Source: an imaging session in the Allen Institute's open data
# Somatostatin cells in visual cortex keep most of their range for a film and a running mouse

For an hour a mouse watched flashed photographs and worked for water, and the somatostatin interneurons in its primary visual cortex answered with mostly small, orderly responses. On the grey screen that followed, they fell quiet, even when the mouse ran. Then an unrewarded film began, the mouse ran far more, and the typical cell became about eight times as active as it had been in the task.

The cells did not share equally in this surge, and their behaviour in the task hinted at which would gain most. When the photograph changed, some cells doubled their response while others held back until the new picture was repeated. Those that held back rose far above their task levels in the film, while those that favoured change mostly did not. One small patch of one cell class thus seems to contain both an inhibition that meets change at once and an inhibition that waits for input to persist.

## The circuit and the experiment

Somatostatin (Sst) cells inhibit the dendrites of pyramidal cells, the main excitatory neurons of cortex. Other work shows that they gather input from a wide area and are inhibited by another class of interneuron, the VIP cells. The synapses that excite them facilitate, meaning that they strengthen during a train of spikes. In slices, the fifth input of a 25 Hz train is about eight times the first (Journal of Neuroscience, 2022, PMC9410751). Sst cells should therefore be most sensitive to sustained firing in their neighbours.

This Allen Institute session followed 23 labelled cells in a five-month-old female mouse. They lay in one plane 275 µm deep, roughly lower layer 2/3, and were imaged 31 times a second with the calcium indicator GCaMP6f. One cell behaved unlike the rest and is described last. Population figures refer to the other 22.

A photograph appeared for 250 ms every 750 ms, and the mouse earned water by licking when it changed to another of eight. Licking early postponed the change. The picture changed 112 times, and 152 flashes were omitted. The mouse had trained on different pictures and was seeing this set in a third session, so it was recent but no longer new. Five minutes of grey came before and after the task, followed by ten repeats of a 30-second film. The mouse was eager and impulsive: it caught 92 of 107 scored changes, but it also licked on 9 of 16 trials with no change and cut short 823 of 951 trials by licking early.

"Activity" below is the percentage rise in fluorescence over its level in the still mouse facing grey. A "response" is the rise caused by one flash. Neither is a spike count: the indicator probably exaggerates large differences and can miss slow, steady firing. A constant background from the detector also makes the percentages too small, especially in dim cells.

## Running multiplies what vision supplies

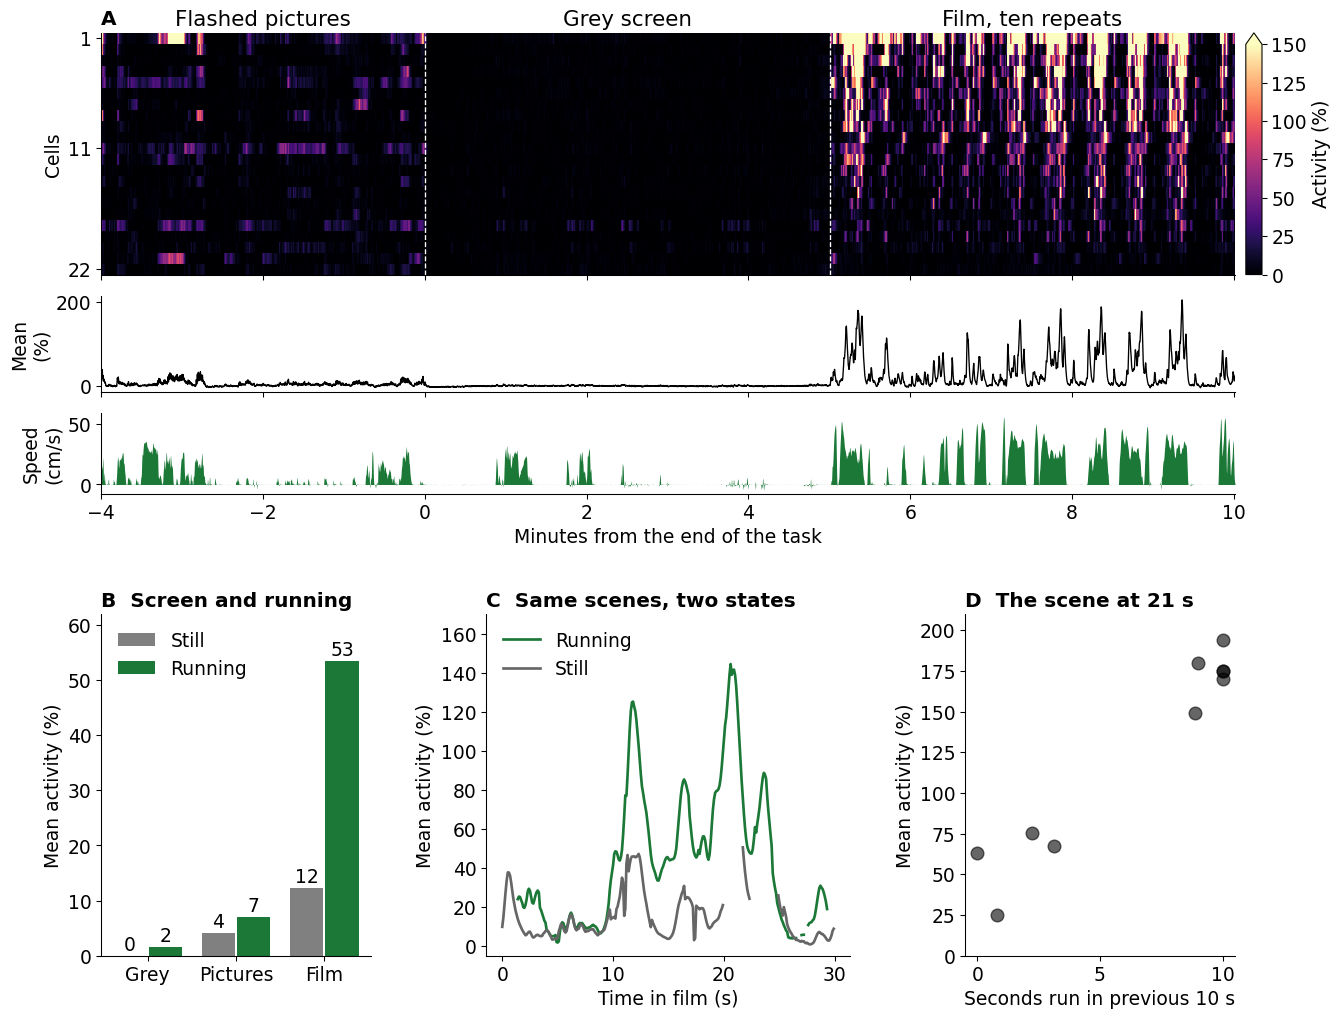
**Sst cells needed both visual drive and an active animal to reach their highest levels.** Running in front of the grey screen raised mean activity by only 1.6%. Flashed pictures gave 4% in the still mouse and 7% in the running mouse. The film gave 12% and 53% (panels A and B). The mouse ran for half of the film but only 4% of the task, so the eightfold surge combines both influences; in the still mouse it was about threefold. Seventeen of the 22 cells reached a higher peak in five minutes of film than in the whole hour of the task.

The cells followed the film's content closely. A typical cell's time course on odd and even repeats correlated at 0.90, and 85% of all the activity fell between seconds 10 and 25. The mouse also tended to run at particular scenes, which inflates the raw comparison. Comparing identical moments of the film, running raised activity 2.7-fold, from 14% to 37%, and it did so in every one of the 22 cells (panel C; p < 0.001 against shuffled repeats). The boost depended on the scene and was almost absent between seconds 4 and 9.

Arousal alone was not enough. During the 27 seconds of running on grey after the task, the pupil was as wide as during running in the film, yet the cells barely stirred. Nor was the surge stray light from the surrounding mesh of fibres, the neuropil. Subtracting that signal in full removed only 6% of the film activity.

This agrees with reports that locomotion boosts Sst cells during visual stimulation, especially with large stimuli (Pakan et al., 2016; Dipoppa et al., 2018). It does not fit the simplest account of running, in which VIP cells switch Sst cells off. One possible cause is that a continuous film and running together keep pyramidal cells firing long enough for their synapses onto Sst cells to facilitate more than they do in brief flashes. The film also came last and differed from the task in motion, content and reward, so duration is only one candidate.

**At one scene, the boost seemed to take seconds to build.** The strongest scene came 21 seconds into the film. On six repeats the mouse had run for nearly all of the previous ten seconds, and activity reached 149–194%. On the other four it reached 25–76%, although on three of them the mouse was running by then (panel D). Across the active half of the film, the last ten seconds of running predicted about 60% of the variation in held-out repeats, and the last second about 30%. Pupil size fell between the two.

A slowly accumulating modulator such as acetylcholine could do this, but that is a guess, and a long run was not always needed. At the next strongest scene, 12 seconds in, two repeats with almost no prior running reached 114% and 129%, close to the 123–144% seen after long runs. The longer history predicted better on only seven of ten repeats, and long and short runs boosted flash responses about equally during the task.

## A change of picture divides the cells

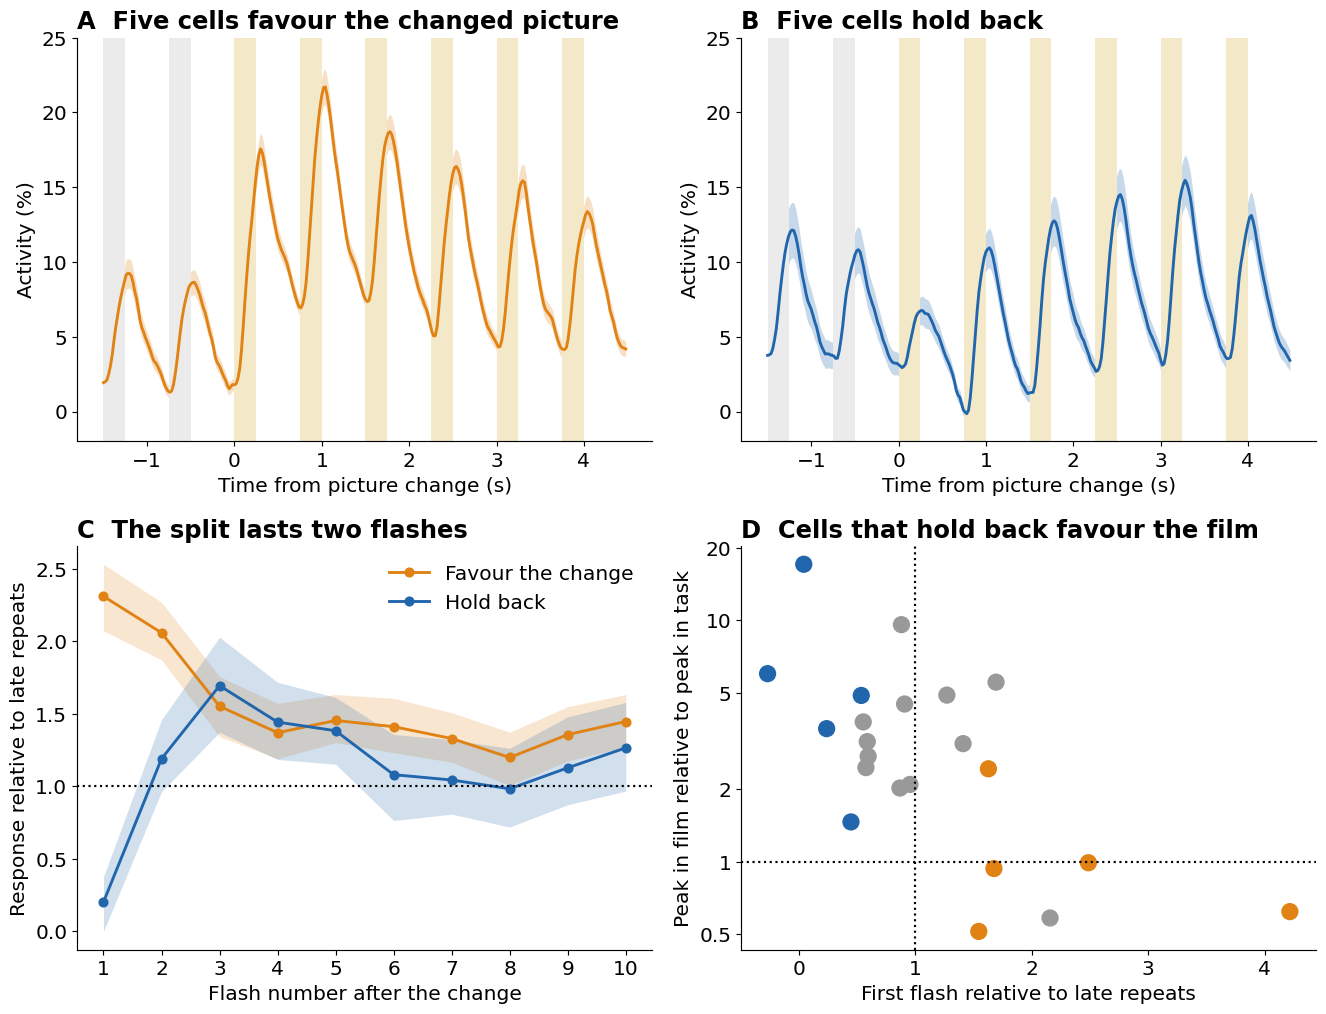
**The first flash of a changed picture pushed Sst cells in opposite directions.** The population average hid this. It was 1.03 times the response to late repeats of the same picture, meaning those after the tenth flash. Yet five cells responded significantly more to the first flash, averaging 2.3 times their late response. Five others responded significantly less, averaging 0.2 times (panels A and B, where shaded bars mark flashes). Four of these five had small flash responses, so the fifth dominates their average trace. The other twelve showed no clear difference, and the cells formed a continuum with no obvious gap.

The cells that held back recovered on the second flash, and by the third the two groups were alike (panel C). Each cell's tendency was stable: their ranking in the first and second halves of the session correlated at 0.85. Groups picked in one half kept their behaviour in the other.

Changes bring licking, and licking moves the brain. This explains part of the dip, since the cells that held back also fell to about 0.7 when the mouse licked at an unchanged picture. Allowing for movement removed the effect in one of them and left the group at 0.4. It left the change-favouring cells at 2.3. Changes also follow a pause in licking. Against repeats that followed a similar pause, all five change-favouring cells and three of those that held back still stood out. The split was already present within 220 ms of the flash, when the brain had barely begun to move and well before the typical lick at 480 ms. It also appeared, less certainly, on the 15 changes that the mouse missed, which went unrewarded.

The division carried over to the film (panel D). In the five cells that held back, the film's peak was a median of 4.9 times the cell's highest level in the task. In the five that favoured change it was 0.9 times. Across all 22, a stronger preference for change went with a smaller gain from the film (rank correlation −0.55, p = 0.008). The relation survived allowing for brain movement and neuropil, and was weaker in the still mouse (−0.43). It concerns how each cell used its own range. Whether the cells that held back were also the most active in absolute terms is less certain (−0.37, p = 0.09, with the detector background removed).

Other work has found both kinds of dynamics in visual cortex. During ten seconds of high contrast, 68% of Sst cells declined and 32% grew more responsive (Nature Communications, 2022, PMC8873261). This session raises the possibility, which needs testing in other mice, that such dynamics are tied to how strongly a cell is recruited by continuous natural input. One property could explain both observations. A cell that depends on accumulated input would respond poorly to a first flash and strongly to a film. A cell that simply follows adapting pyramidal inputs would do the reverse. Alternatively, VIP cells, which respond to unfamiliar pictures in this task (eLife, 2020, PMC7043888), might briefly inhibit only some Sst cells. Neither input was recorded.

**The population as a whole peaked after the decision.** Responses to the second and third flashes were about 1.5 times the late level, and by then the mouse was usually drinking. This delayed rise seems to owe much to the animal's state. The third flash reached 1.65 after rewarded changes but only 0.74 after the 12 usable unrewarded ones. Even a fruitless lick was followed by a response 1.2 times the usual size.

The pupil, which widened by about 9% after a change, points the same way. In the still mouse, responses were 1.8 times larger when the pupil was in its widest fifth than in its narrowest, judged against the surrounding five minutes. Twenty of the 22 cells showed this direction. The slow trend went the other way: over the hour the pupil widened by 29% while responses fell by 28%, whether through habituation or drift in the recording. Brief arousal may raise the gain of the same pathway that running does. Licking, reward and arousal cannot be separated here.

## Inhibition is specific to picture, gaze and moment

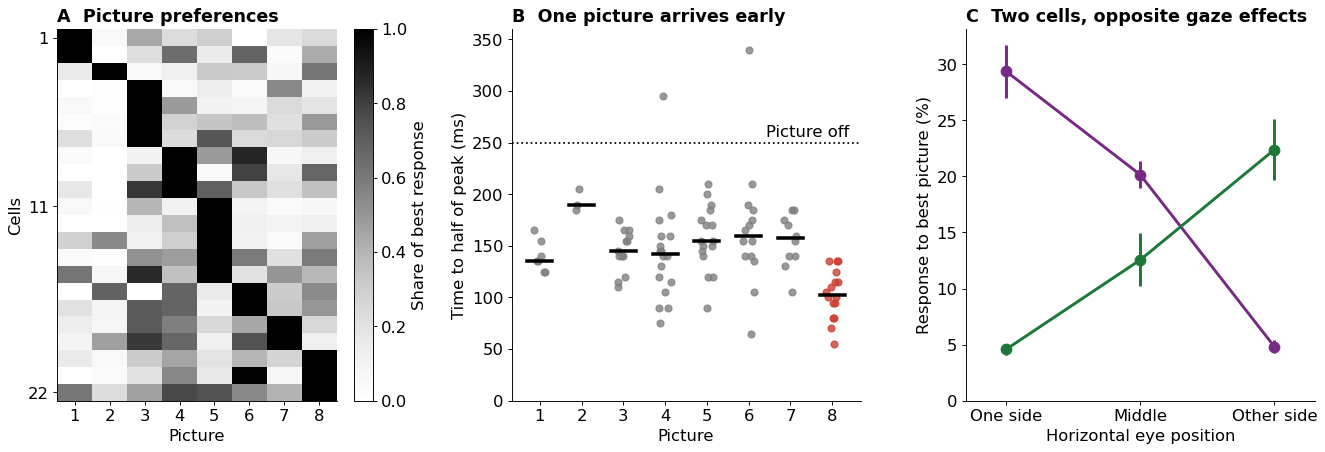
**Each cell had its own favourite pictures.** Cells that pool widely might be expected to respond to everything alike, but all 22 distinguished among the eight photographs. A typical cell's best picture evoked an 8% response, 3.7 times its average to the others, and only two or three pictures reached half of that best response. Every picture was the favourite of at least one cell (panel A), and 17 cells kept the same favourite across both halves of the session. From a single held-out flash, the recorded cells identified the picture 74% of the time, where chance is 12.5%.

The responses also depended on where the eye pointed. In two of the clearest cases, one cell's response to its best picture fell from 29% to 5% across horizontal eye positions, while another's rose from 5% to 22% (panel C). Eye position improved the prediction of held-out responses in 19 cells, beyond what pupil, running, brain movement and elapsed time provided. It explained about 3% of flash-to-flash variance on average, which was more than the pupil explained, and about 15% at most.

The gain in prediction largely vanished if gaze was assumed to affect all pictures equally. The likely reason is that eye movements slide different features of each photograph across a cell's receptive field. These Sst cells appear to sample particular features in particular places, so each scene calls up its own pattern of inhibition.

**The picture helped to set when inhibition arrived.** Across 97 clear pairings of cell and picture, responses reached half their peak at a median of 140 ms and peaked at 280 ms, just after the flash ended. These times include the indicator's own delay. One picture was consistently early, at about 100 ms against 135–190 ms for the other seven (panel B). It led in 15 of the 16 cells that responded to it, typically by 40 ms, although it was not the strongest stimulus.

Cells also kept a loose order. The fastest reached half its peak at 55–125 ms depending on the picture, and a slow one at 135–210 ms. Picture and cell together predicted about half the variation in onset timing. The cells that favoured change and those that held back had the same median timing. A lead shared by so many cells is probably inherited from their inputs. Coarse, high-contrast structure in that picture is one possible cause, but the pictures were not available to check.

The end of a flash rarely recruited anything. Only two of the 97 responses, both in one cell, rose mainly after the picture vanished, and that lateness did not last through the session.

## Gaps, silence and one exception

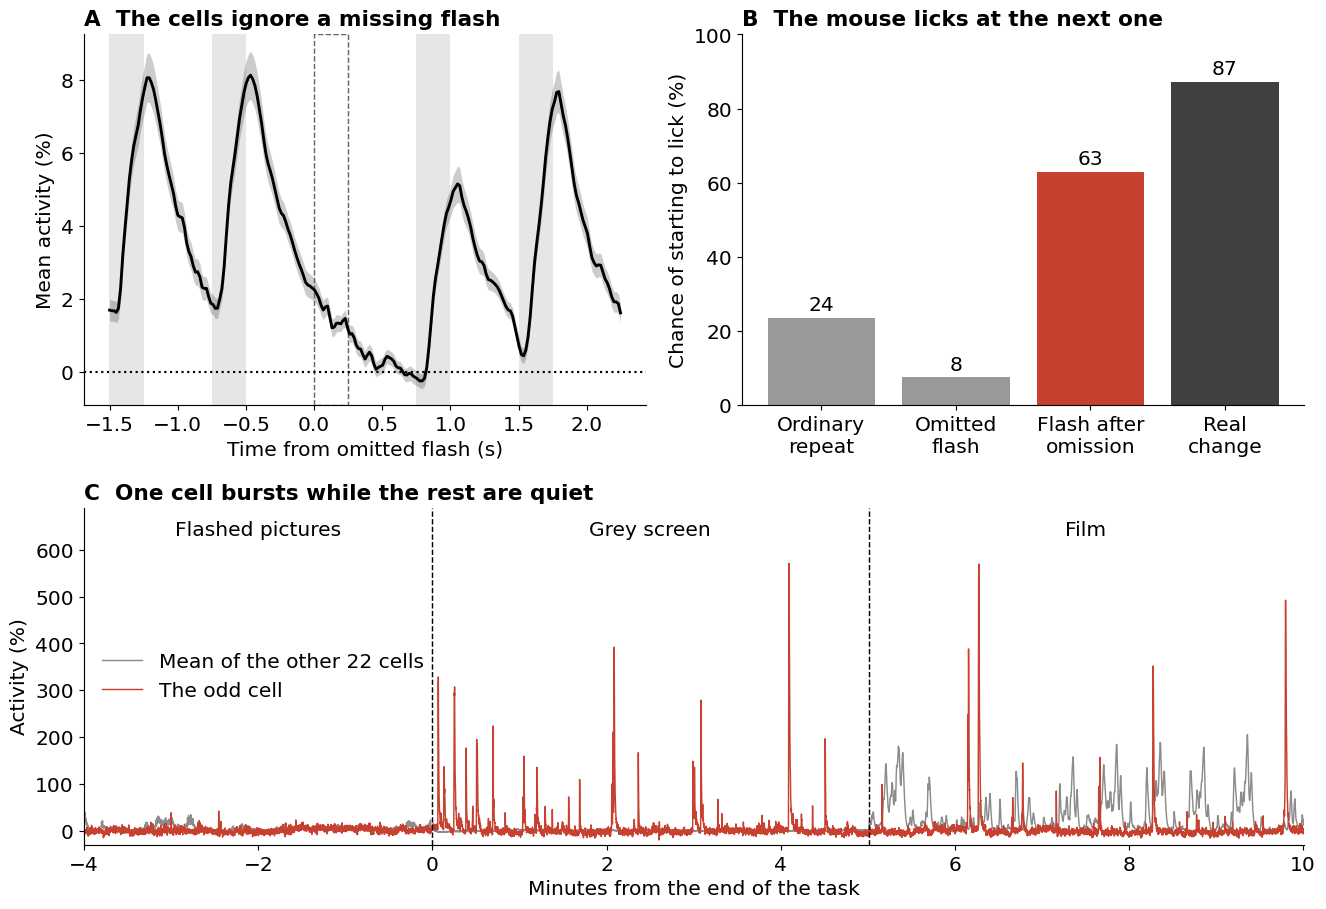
**Sst cells did not signal a missing flash.** None of the 22 increased its activity during omissions. The population simply decayed to its grey-screen level (panel A). The next flash evoked 0.88 of the usual response, so the extra rest brought no rebound. VIP cells are known to ramp up during omissions, most strongly with familiar pictures (eLife, 2020, PMC7043888). They could contribute to this quiet, but the loss of visual drive is enough to explain it.

The mouse did react to the gap. It began licking on 24% of ordinary repeats, 8% of omissions and 63% of the flashes just after an omission, compared with 87% of real changes (panel B). The excess was smaller but remained after three seconds without a lick, at 64% against 40% for ordinary repeats. The animal therefore often treated a returning picture as a new one.

The change-favouring Sst cells did not make that mistake. They gave 1.1 times their usual response after an omission, against 2.3 at a true change. If their preference for change comes from adaptation to a particular picture, that adaptation survives 1.25 seconds of grey. The signal that prompted these false licks probably lies in other cells.

**One cell kept bursting when the others were quiet.** It produced 27 large bursts, each more than doubling its fluorescence, in the ten minutes of grey screen. The other 22 cells together produced none. Its rate was 0.5 bursts a minute during the task and 3.6 in the grey period afterwards, beginning four seconds after the last flash (panel C). It was not blind to the pictures: 29 of its 30 task bursts came during runs of just two of them. The film did not raise its average activity but drew seven bursts, nearly as many as the first grey period, all at one of two scenes.

It may be an unusual Sst type, although release from its neighbours cannot be the whole explanation, since several film bursts came while they were active. It may equally be a mislabelled neuron. Rare, large bursts are typical of pyramidal cells (Dipoppa et al., 2018), and this mouse line can label some pyramidal cells in the hippocampus (Frontiers in Neural Circuits, 2020, PMC7197702).

## What this suggests about the circuit

In this mouse, Sst activity was low on a blank screen, specific to the scene, and greatly amplified in an active animal. The task used less than half of the typical cell's range, and a cell that looked feeble during flashes could be among the most active in the film.

If calcium reflects output, a change of picture initially shifts which cells supply Sst inhibition. Its effect on the total is less clear: unchanged in fluorescence, but 0.6 of the usual level in spikes inferred from it. Some pyramidal dendrites would be briefly released and others more tightly held, before inhibition rises more generally a second later if the mouse responds and drinks. That consequence is a hypothesis, since the targets were not recorded. The evidence comes from 23 cells on one day and cannot show whether the division reflects molecular subtypes or this early stage of familiarity with the pictures.

